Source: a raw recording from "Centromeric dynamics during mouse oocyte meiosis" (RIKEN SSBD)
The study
A collection of confocal time-lapses of mouse oocytes in meiosis, on SUMO, PIAS ligases, Sgo2 and PP2A at centromeres, and on centromeric cohesion.

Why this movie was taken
It is one of several recordings of oocytes expressing PIAS1(dn), the dominant-negative C350S form of this SUMO ligase, tagged with mNeonGreen (green). H2B-mCherry (magenta) marks chromosomes. Other oocytes in the collection express mNeonGreen-CENP-C; that they are the controls for this movie is likely but not stated. Single fluorescence panel, no transmitted light. Each frame is a maximum projection of 10 planes 2.7 µm apart, so depth is lost and only part of the oocyte is covered. 0.068 µm per pixel, field 30 µm, smaller than a whole oocyte. 45 frames about 20.1 min apart, 0 to 882.5 min; fast events can fall between frames. The stage at the first frame and any treatment times are not recorded. Jumps of the whole field are probably the microscope re-centring on the chromosomes. Images are smoothed, gamma 0.8, with one fixed contrast per channel; a weak channel can show mostly background. Bleaching is uncorrected. The recording was not chosen for what it shows and may be uneventful.
Question the movie was meant to answer (inferred): in an oocyte expressing PIAS1(dn), where is the fusion over time, and how do the chromosomes behave?

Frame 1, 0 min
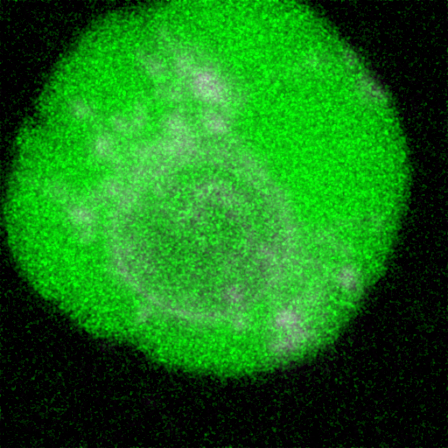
A mouse oocyte waits in prophase I with its homologues joined as bivalents inside a large nucleus, the germinal vesicle. When meiosis resumes, the envelope breaks down, the chromosomes condense and a spindle aligns them; cohesin is then cleaved along the arms in anaphase I, while Sgo2 and PP2A protect it at centromeres until meiosis II. PIAS1 is a SUMO E3 ligase, and the C350S mutant is expected to compete with the normal enzyme, so this oocyte tests where the inactive ligase goes and whether chromosome behaviour suffers.

The oocyte is most likely still arrested, with its germinal vesicle intact. The fusion fills a sharply bounded body about 27 µm across, the size of a germinal vesicle and far too small for a whole oocyte, while the surrounding cytoplasm is nearly dark; PIAS1(dn) is therefore strongly nuclear. It is depleted in a round region about 12 µm wide, probably the nucleolus, where the remaining signal may come from nucleoplasm above or below in the projection. H2B-mCherry marks a faint rim around the nucleolus and diffuse clumps elsewhere, some near the nuclear edge, so the chromatin is not yet condensed into bivalents. The rim suggests the perinucleolar chromatin typical of fully grown oocytes. No centromere-like foci of the fusion stand out against the bright nucleoplasm.

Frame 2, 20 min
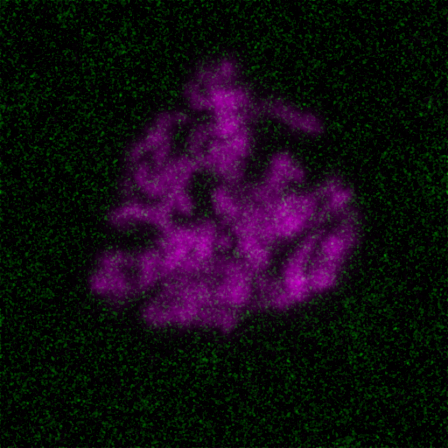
The germinal vesicle has broken down: the oocyte has resumed meiosis and entered early prometaphase I. Its nuclear boundary is gone, and the PIAS1(dn) pool it held has fallen to a low, even level. With the envelope open, at least part of the fusion has spread through the cytoplasm, which is about two to three times brighter than it was around the intact nucleus. A mouse oocyte has over twenty times the volume of a 27 µm nucleus, so dilution alone could explain the loss; degradation could add to it, and bleaching this abrupt is unlikely.

The chromosomes have condensed at the same time. The diffuse H2B-mCherry clumps and perinucleolar rim have become bright, thick, curved bodies, probably bivalents, and the nucleolar void has gone, as expected when the nucleolus disassembles. The bivalents lie in a loose cluster about 18 µm across, with one rod-like body apart, and are not aligned on a plate. The fusion is no brighter over the chromatin than beside it, so binding to chromosomes is not detected, and no centromere-like foci are visible.

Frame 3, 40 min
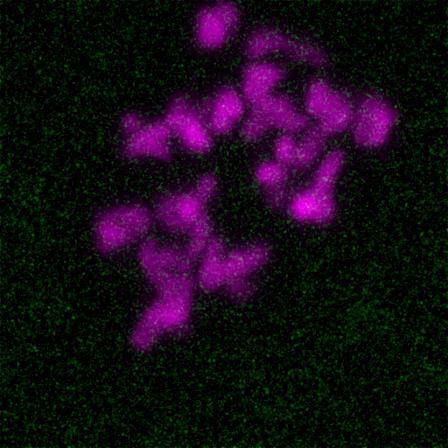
The oocyte is in prometaphase I, and its bivalents have condensed further and separated from one another. The crowded H2B-mCherry mass has resolved into compact, smooth-edged rods, bent bodies and rounder ones, most about 2-4 µm across. I can distinguish roughly 15-18, compatible with the mouse's 20 bivalents given the overlap in projection and one lying at the edge of the field.

The bivalents have also spread, from about 18 µm to some 23 µm along the longest axis, leaving a space nearly free of chromatin between an upper arc and a lower group. In other mouse oocytes, microtubules assemble into a central ball after nuclear breakdown and chromosomes move to its surface; that probably explains the space here, but no spindle marker confirms it. No plate has formed.

PIAS1(dn) remains near background, with no centromere-like foci. It has not visibly re-concentrated on the condensed chromosomes, though a weakly bound pool could be missed.

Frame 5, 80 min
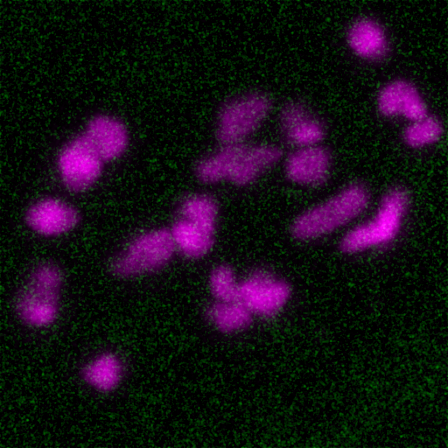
The oocyte is still in prometaphase I, and its bivalents have moved farther apart instead of gathering into a belt or plate. Their spread has grown from about 23 µm to about 30 µm, mostly in the first 20 min, and now exceeds the former nucleus, so active outward movement is more likely than passive drift. In other mouse oocytes, an expanding microtubule ball, helped by chromokinesins, pushes chromosomes outward at this stage; that is probably happening here. The bivalents over the middle could sit on its near or far side, since depth is lost.

The bivalents have also individualised: about 18-20 compact, smooth rods, bent bodies and rounder ones are now distinguishable, consistent with 20 intact bivalents, though touching bodies leave the count uncertain. A lack of alignment this soon after nuclear breakdown is not evidence of a PIAS1(dn) defect.

PIAS1(dn) stays near background, with no centromere-like foci, so detectable re-concentration has not followed chromosome separation.

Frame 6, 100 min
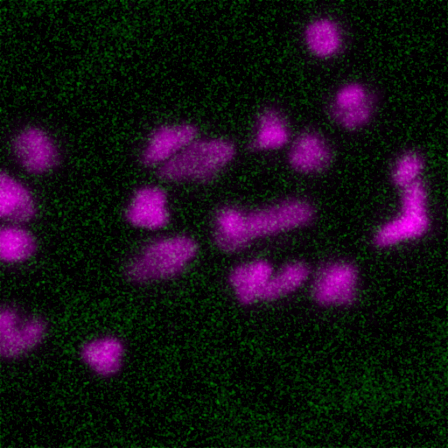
The oocyte is still in prometaphase I. Its bivalents have stopped obviously spreading, but continue to move relative to one another. Their longest span remains about 30 µm, a minimum now that several bodies are cut by the field edge, and no plate has formed.

If I match neighbours correctly, upper bivalents moved one way by some 3-5 µm, while the bent right-hand body and the lower group moved the opposite way. A field shift alone cannot explain opposing movements. They could reflect chromosomes sliding over a microtubule ball, or the whole assembly turning; 20 min sampling cannot separate these. Touching bodies at the left and lower centre have also separated. Several rods share a similar tilt, which might hint at a developing spindle axis, but they already did at 80 min.

About 18-21 bodies are distinguishable, still compatible with 20 intact bivalents. PIAS1(dn) remains near background, without centromere-like foci.

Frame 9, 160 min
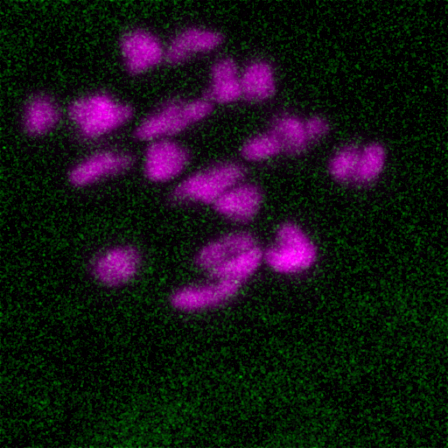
The oocyte is still in prometaphase I, but its bivalents have reversed their outward spread and are gathering. Their longest span has fallen from at least 30 µm to about 24 µm, with most of the inward movement between 120 and 140 min and little further gain since. A shift of the field cannot shorten distances between chromosomes, although turning of the assembly toward the viewing axis could contribute in projection.

Several rods now share a shallow tilt, more clearly than at 100 min. Bivalents probably stretch this way when their homologous kinetochores are pulled toward opposite poles, so the microtubule ball may be becoming bipolar. No plate exists yet, and outlying bivalents remain at either side. About 17-20 bodies are distinguishable, and paired ones may simply overlap, so nothing shows that homologues have separated.

PIAS1(dn) forms no centromere-like foci. A faint haze, stronger in cytoplasm beyond the chromosomes, has roughly doubled since the first frames after nuclear breakdown. Unchanging autofluorescence would not rise like this, so much of it is probably cytoplasmic fusion.

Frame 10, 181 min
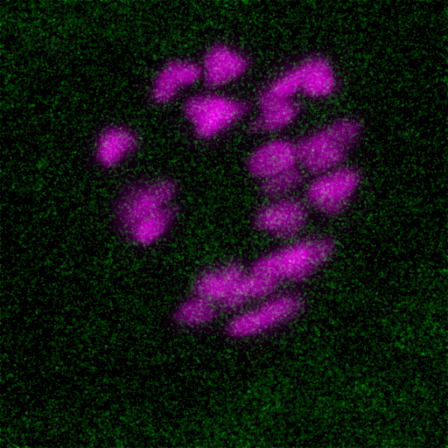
The oocyte is still in prometaphase I, and its bivalents are gathering more tightly, now as an irregular ring around a space nearly free of chromatin. Their longest span has fallen from about 24 µm to about 20 µm, and the far-lying bivalents on either side have come closer to the rest. In other mouse oocytes, chromosomes form a ring-like prometaphase belt around the forming spindle before biorienting; this could be such a belt seen obliquely. A microtubule ball still carrying bivalents on its surface, or turning of the assembly in projection, could look similar, and individual paths cannot be followed across this interval.

The lower rods keep a shared shallow tilt, in line with tension along a developing spindle axis, but other bodies are round or bent, so alignment is incomplete. About 17-19 bodies are distinguishable, with overlaps; nothing shows homologue separation. PIAS1(dn) remains near background, without centromere-like foci.

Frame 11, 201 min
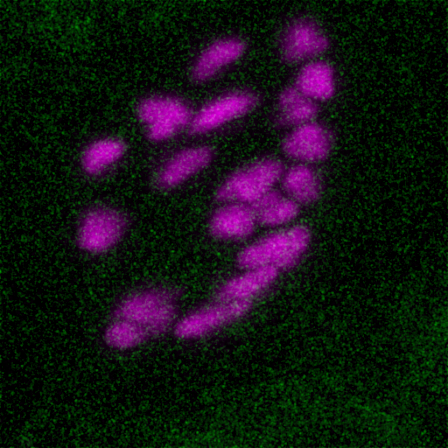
The oocyte remains in prometaphase I, and its bivalents are being rearranged rather than drawn steadily into a plate. Their longest span has lengthened from about 20 µm to about 26 µm, while the width across it stays near 16 µm. The ring has opened into a longer, uneven array, with rods now lying across part of its upper space. The tightening I described at 181 min was therefore not sustained; turning of the assembly in projection may explain part of both changes, alongside real sliding over the microtubule mass.

About eight bodies, now including several upper ones, are elongated with a similar tilt. This strengthens the case for opposing pulls along a developing spindle axis, though rounder bodies on the right and left are not visibly stretched that way, or are seen end-on. About 18-20 bodies are distinguishable, compatible with 20 intact bivalents. PIAS1(dn) remains a faint cytoplasmic haze at most, without centromere-like foci.

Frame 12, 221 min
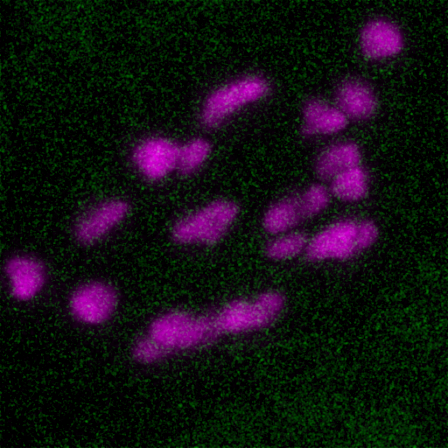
The oocyte is still in prometaphase I, and its bivalents have spread out again, so neither of the gatherings at 160 and 181 min led to a stable belt. Their longest span has grown from about 26 µm to roughly 31 µm while the width across it stays near 16 µm. The right-hand group has moved outward and a chromatin-poor space has reopened between the upper and lower bivalents.

The array's long axis now lies within some 10° of the tilt shared by many rods. If that tilt marks the spindle axis, the bivalents are strung out along it, with rounder ones near both ends, rather than gathered at an equator. A lengthening, immature bipolar spindle could do this, but rotation in projection remains possible.

About 17-21 bodies are distinguishable. Some are small, but end-on views or overlap could explain that, so homologue separation is not shown. About 200 min after nuclear breakdown, an absent plate is not yet abnormal. PIAS1(dn) still forms no centromere-like foci.

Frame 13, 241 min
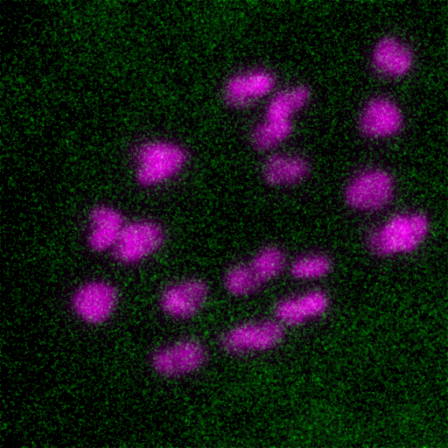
The oocyte is still in prometaphase I, and its bivalents keep changing places without settling at an equator. The middle of the array has cleared, leaving a chromatin-poor space about 10 µm across, ringed by bivalents. The outlying bivalent at the left has probably moved inward by some 6 µm, and a touching pair from the centre appears to have joined the lower group, though identities across 20 min are uncertain. The longest span has begun to shorten, from about 31 to 29 µm, while the array is slightly broader across.

This favours bivalents sliding over, or held around, a broad microtubule mass. It weakens my suggestion at 221 min that they are strung out along a spindle axis: the lower rods still share a shallow tilt, but the array's long axis now diverges from it by about 20°. Rounder bodies on both flanks may be unstretched or seen end-on.

About 17-19 bodies are distinguishable, with no sign of homologue separation. PIAS1(dn) remains a weak cytoplasmic haze, without centromere-like foci.

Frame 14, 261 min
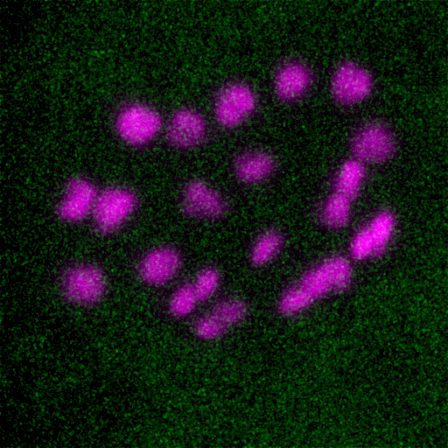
The oocyte is still in prometaphase I, and its bivalents have been reorganised again around the microtubule mass. The longest span has fallen from about 29 µm to about 25 µm, with most bivalents in a rounder shell and three fainter ones over its middle, probably on the near or far side of the mass.

The shared tilt of the rods has turned from shallow to roughly 40-60° in the right and lower groups. Counterclockwise turning of a developing spindle could cause this, but the two touching bivalents on the left flank turned by only about 7°. Local sliding and stretching must therefore contribute, unless I have mismatched bodies. Upper bivalents look rounder, so they are unstretched or seen end-on.

No plate exists about 240-260 min after nuclear breakdown. That alone does not show slow alignment: a dividing oocyte of this collection that expresses CENP-C, probably a control, also lacked a tight plate at a similar stage, and normal mouse oocytes become bipolar slowly, after several attempts [PMC7253481]. About 18-20 bodies are distinguishable, without evidence of homologue separation; the two-lobed rods are probably stretched bivalents. PIAS1(dn) still forms no centromere-like foci.

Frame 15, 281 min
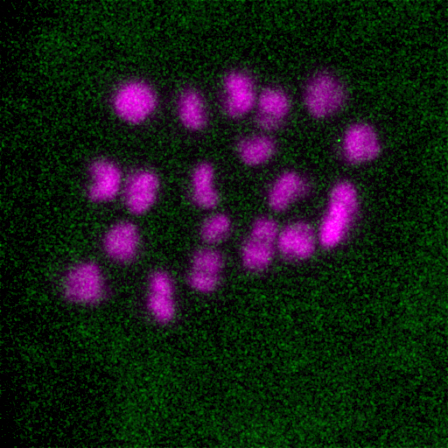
The oocyte is still in prometaphase I, but its bivalents now look more uniformly oriented, as if opposing pulls were acting on more of them. Many rods have steepened from roughly 40-60° to about 70-105°, and several upper bivalents that were rounder at 261 min are now elongated this way too.

The touching pair on the left is informative: each body has turned on its own axis, while the line joining them has barely rotated. This favours bivalents pivoting individually as kinetochore attachments and tension change, probably on a developing bipolar spindle, over rigid turning of the whole assembly.

The right and lower-right bivalents have moved inward, shortening the longest span modestly from about 26 to 24 µm. Bivalents still spread about 17 µm along the shared tilt, so there is no plate. About 19-20 bodies are distinguishable, without evidence of homologue separation. PIAS1(dn) remains a faint haze; one pinpoint beside a bivalent is probably noise.

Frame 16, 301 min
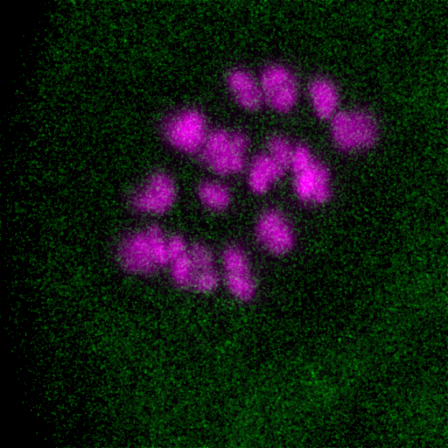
The oocyte is still in prometaphase I, and its bivalents have drawn closer together without forming a plate. Their longest span has fallen from about 24 to 20 µm, and several now overlap. The depth across the array, roughly along the tilt the rods share, remains about 16 µm, so this is not alignment at an equator. A similar tightening at 181 min was lost.

Many rods, especially the upper and lower ones, have turned further the same way and now lean at about 105-125°, though a few bodies do not. This third consecutive turn in one direction suggests that the developing spindle axis itself is rotating, alongside the local pivoting I favoured at 281 min. About 16-19 bodies are distinguishable; homologue separation is not shown.

The faint haze ends at a curved edge, probably the oocyte's surface, so it comes from the cell. It is about three times brighter than just after nuclear breakdown, so it is probably mostly cytoplasmic PIAS1(dn) rather than fixed autofluorescence. The array stays about 14 µm from this edge, without clear movement toward the cortex. No centromere-like foci appear.

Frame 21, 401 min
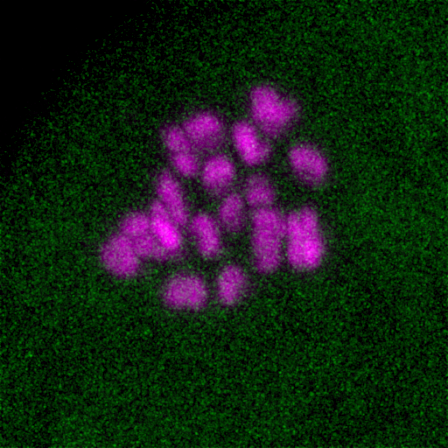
The oocyte is still in prometaphase I, but this time the gathering of its bivalents has lasted. The longest span fell from about 20 to 16 µm by 341 min and has stayed there. The rods have kept a tilt of roughly 90-125°, so the turning I attributed to a rotating spindle axis at 301 min did not continue; the axis has probably settled.

Around 381 min many rods were long and nearly parallel, as expected of bivalents pulled toward opposite poles, but by 401 min several look shorter and more separate. Tension may have relaxed, or the spindle may have tipped toward the viewing axis. About 17-20 bodies remain, with no two departing sets, so nothing shows anaphase I.

They still spread some 14 µm along their tilt, so the alignment is loose, though an obliquely viewed plate could look broad. That is not clearly a defect: oocytes of this collection that express CENP-C, probably controls, still spanned about 17-22 µm between 321 and 421 min. The fusion shows no centromere-like foci.

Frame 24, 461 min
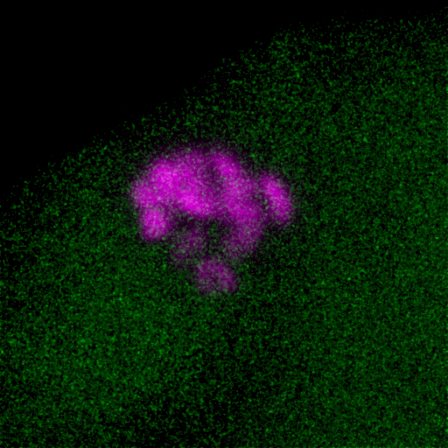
The oocyte has passed from metaphase-like alignment through anaphase I. By 421 min the bivalents had flattened to about 11 µm along the axis of their rods, a loose alignment rather than a tight plate. By 441 min some 35 smaller, dimmer bodies lay in an upper and a lower group about 23 µm end to end, with several between. That is near the 40 expected when 20 bivalents split, so arm cohesion was evidently lost despite PIAS1(dn). The bodies in between may be lagging or simply still in transit.

Now one dense mass, about 11 µm wide, lies just beneath the oocyte surface, with fainter bodies trailing inward. It carries only about half of the total H2B-mCherry signal of the frame before, so it is probably one homologue set, with its partner outside the field or planes. Both sets falling back together should have kept nearly all of the signal. Deeper in the oocyte, inward of the mass, a patch has lost about half of its PIAS1(dn) haze; it was not there at 441 min and could be the start of a furrow or a spindle midzone. No polar body is visible.

Anaphase came roughly 400-440 min after nuclear breakdown, so the loose alignment caused no prolonged arrest. PIAS1(dn) forms no foci.

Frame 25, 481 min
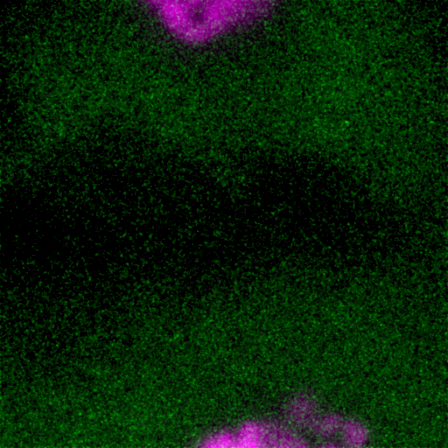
The oocyte has separated its homologues into two sets and is probably dividing to form the first polar body. H2B-mCherry now marks two chromatin masses at opposite edges of the field, with about 23 µm clear between them and both cut off. The microscope has now re-centred between the sets, bringing both into view.

A band about 8 µm wide, poor in the fusion's haze, crosses between the masses, roughly perpendicular to the line joining them and darkest at the left. A smaller haze-poor patch already lay inward of the single mass at 461 min, so this may be its extension. The band fits a cleavage furrow or a cleft between oocyte and polar body; a midzone that excludes the haze is an alternative, and without a membrane marker completion cannot be judged.

No chromatin bridge or laggard is visible in the gap, but two or three fainter bodies lie loosely beside the lower mass, possibly late arrivals. PIAS1(dn) shows no concentration on either visible edge of chromatin.

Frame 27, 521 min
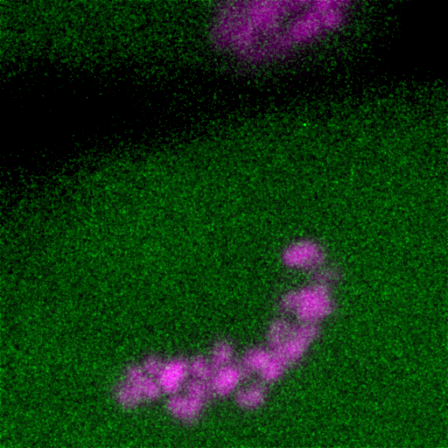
The oocyte has set off its first polar body and is probably reorganising its retained chromosomes for meiosis II. The cleft is now dark on both flanks and bordered by a sharp, curved oocyte surface, strengthening cleavage over a haze-excluding midzone. Faint signal remains at its centre, so a last connection cannot be excluded. The chromatin beyond it, in what is probably the polar body, looks smooth and dimmer; it may be decondensing or partly outside the planes.

The set in the oocyte was still clumped at 501 min, with loose bodies beside it. By 521 min it has opened into an arc about 19 µm long and 3-4 µm thick, with roughly 12-15 resolvable bodies. These are probably dyads spreading around a forming meiosis II spindle; an obliquely viewed, immature plate could look similar. Overlap prevents testing for 20 dyads or premature sister separation. The chromosomes remain condensed without a visible nucleus, and PIAS1(dn) haze shows neither nuclear accumulation nor centromere-like foci.

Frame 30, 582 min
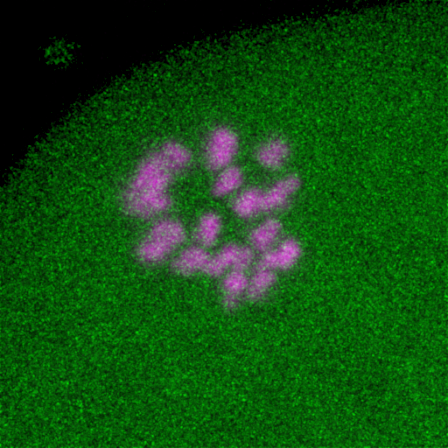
The oocyte has moved into prometaphase II, and its retained chromosomes are scattering and regathering, probably as a meiosis II spindle assembles. By 542 min the arc had broken into separate bodies spread over some 22 µm. By 562 min they had drawn into about 15 µm, and they now form a rounder group about 12-13 µm across, with its centre roughly 11 µm beneath the oocyte surface.

About 15-18 bodies are distinguishable, with several merged on the side nearest the surface, so 20 dyads remain plausible. Nothing shows that sister chromatids have separated prematurely, which would be expected to give many more, smaller bodies; centromeric cohesion therefore shows no obvious failure. The absence of a linear plate could mean incomplete alignment or a plate seen face-on, although the shared tilt of several rods argues against a purely end-on view.

The PIAS1(dn) signal in the cytoplasm has risen by well over half since 521 min, faster than at any time in meiosis I. The oocyte is probably accumulating the fusion, by translation or slower degradation, although imaging nearer the surface could add to it. It is no brighter over the chromosomes than beside them and forms no centromere-like foci. The polar-body chromatin is now out of view.

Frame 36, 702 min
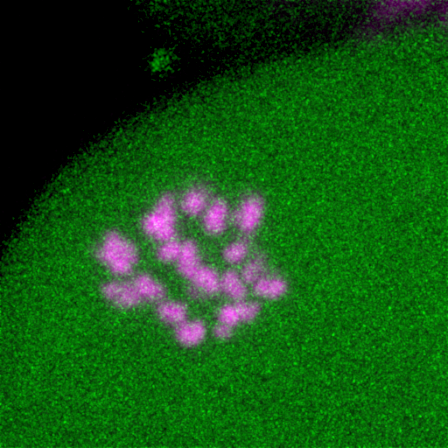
The oocyte remains in meiosis II, with its retained chromosomes held as a stable group, probably by an assembled spindle. H2B-mCherry shows them separating from one another without scattering: between 642 and 682 min about 19-20 bodies were distinct, evenly spread over an oval some 15 by 11 µm. That matches 20 dyads, stronger evidence than at 582 min that sister cohesion survives at centromeres despite PIAS1(dn).

The rounded layout and now varied orientations weaken my argument against an end-on view. A metaphase II plate seen obliquely or nearly face-on is plausible, but a prometaphase shell could project similarly. The layout is not peculiar to PIAS1(dn): a CENP-C-expressing oocyte of this collection forms a similar oval in meiosis II. By 702 min several dyads touch or overlap again, so they are still shifting or the spindle has tilted. No two sets have departed; unfertilised oocytes normally arrest at metaphase II.

The group stays about 10-11 µm beneath the surface. Outside the oocyte, separate chromatin clumps have reappeared, probably in the polar body, where the haze is weaker. PIAS1(dn) still forms no centromere-like foci.

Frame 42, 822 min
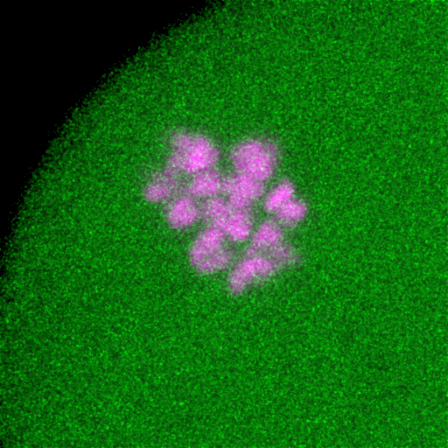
The oocyte remains in meiosis II, and its retained chromosomes have packed closer together without settling into a thin plate. At 722 min about 19-20 bodies were still spread over a round area some 12 µm across. By 742 min the group had narrowed to roughly 9 µm, and from 762 to 802 min many rods shared a shallow tilt, with the group longest across that tilt. This is probably a tilting spindle seen more from the side, with dyads stretched between its poles, though real regrouping could contribute.

A flat plate turned this way should look thin, yet the group stayed some 8-10 µm deep along the rods. That weakens the face-on plate I proposed at 702 min and favours incomplete alignment, unless the view is oblique.

The rods' shared orientation is less clear now, and overlap leaves about 13-16 distinguishable bodies. No sets have departed and no scatter of small single chromatids appears, so centromeric cohesion shows no obvious failure. PIAS1(dn) remains a cytoplasmic haze, without centromere-like foci.

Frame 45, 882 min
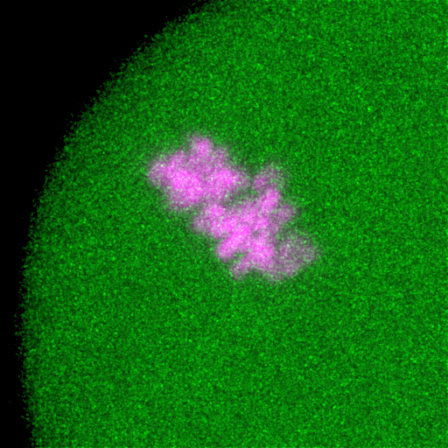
The oocyte is probably completing alignment for metaphase II, with its retained chromosomes gathering into a loose plate. At 842 min about 16-18 bodies were still spread over a broad group, but several rods already shared a steep tilt. By 882 min the group had narrowed along that tilt from about 10 to roughly 7 µm while remaining 12-13 µm long across it. Rods lying across the long axis fit dyads pulled toward opposite spindle poles. Congression and turning of the spindle into side view could both contribute, so the incomplete alignment I favoured at 822 min may have been partly an oblique view. A CENP-C-expressing oocyte of this collection forms a similar loose plate, about 14 by 8 µm.

If the rods mark the spindle axis, it runs roughly parallel to the nearby oocyte surface, as is usual in mouse metaphase II. The notch divides the plate along its length, not between poles, so it does not indicate anaphase II. Overlap prevents a final count, but no single chromatids scatter; centromeric cohesion shows no obvious failure. PIAS1(dn) remains diffuse in the cytoplasm, now brighter than at any time since nuclear breakdown, and no stronger over the chromosomes, without centromere-like foci.

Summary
Meiosis I must separate homologues while centromeric cohesion keeps sister chromatids together for meiosis II. This oocyte began in prophase I, with PIAS1(dn) concentrated in an intact germinal vesicle and depleted over the probable nucleolus. By 20 min the envelope had broken down, the chromosomes had condensed and the fusion had lost its nuclear concentration; the cytoplasm brightened two- to threefold, fitting its release and dilution.

The bivalents then spread to about 30 µm and repeatedly gathered and dispersed, probably around a microtubule mass becoming bipolar. Gathering lasted only from about 341 min and gave a loose alignment by 421 min. At 441 min some 35 smaller bodies marked anaphase I; at 461 min one set, with about half the chromatin signal, lay under the surface. By 481 min two sets lay either side of a probable cleavage cleft, and by 521 min the first polar body was probably set off.

The retained chromosomes stayed condensed and scattered, regathering from about 562 min. About 19-20 bodies, fitting 20 dyads, were distinct at 642-682 min. By 882 min they formed a loose, probable metaphase II plate.

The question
PIAS1(dn) is clearly nuclear at 0 min. Afterwards it is diffuse in the cytoplasm, rising from a trace to a strong signal, and is never brighter over chromosomes than beside them. I saw no centromere-like foci, while CENP-C oocytes of the collection show dozens. Foci weaker than roughly a third of the initial nuclear brightness would be missed here, so a small centromeric pool remains possible.

The chromosomes aligned loosely, yet anaphase I came roughly 400-440 min after nuclear breakdown. Two other PIAS1(dn) oocytes took about 440-500 min. Of three CENP-C oocytes, probably controls, one took about 260-360 min, one about 360-460 min, and one had not divided by 862 min. These ranges overlap, so no delay is shown. Roughly 20 bodies at 642-682 min argue against wholesale premature sister separation, though not against one or two errors.

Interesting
1. The cytoplasmic fusion signal rises about tenfold or more between 20 and 882 min, slowly in meiosis I, fastest in the two hours around and after polar-body formation, then slowly again. Two other PIAS1(dn) oocytes do the same, each after its own anaphase I, and bleaching would work against it. Translation or slower degradation, changing with meiotic exit, could explain it; imaging nearer the surface could contribute. I am confident of the rise, less of its cause. Whole-oocyte volumes, an inert mNeonGreen control and cycloheximide would test this.

2. Bivalents gathered by 181 min, then spread again to about 31 µm by 221 min. Five other oocytes, two with PIAS1(dn) and three with CENP-C, reached only about 23-27 µm, so this looks particular to this cell. Kinetochore attachments or spindle bipolarity may have been unstable; normal mouse oocytes also make several attempts at bipolarity [PMC7253481], and projection of a turning assembly explains some of it. Confidence is moderate. Tubulin and CENP-C imaging in full depth would test it.

3. Anaphase began from an alignment still about 11 µm deep, with bodies between the sets at 441 min and loose ones beside a set at 481 min. This could mean a permissive checkpoint and lagging chromosomes, or normal transit; a CENP-C oocyte was also loosely aligned within an hour of dividing. Confidence is low. Faster imaging with Mad2, then chromosome counts in meiosis II spreads, would test it.

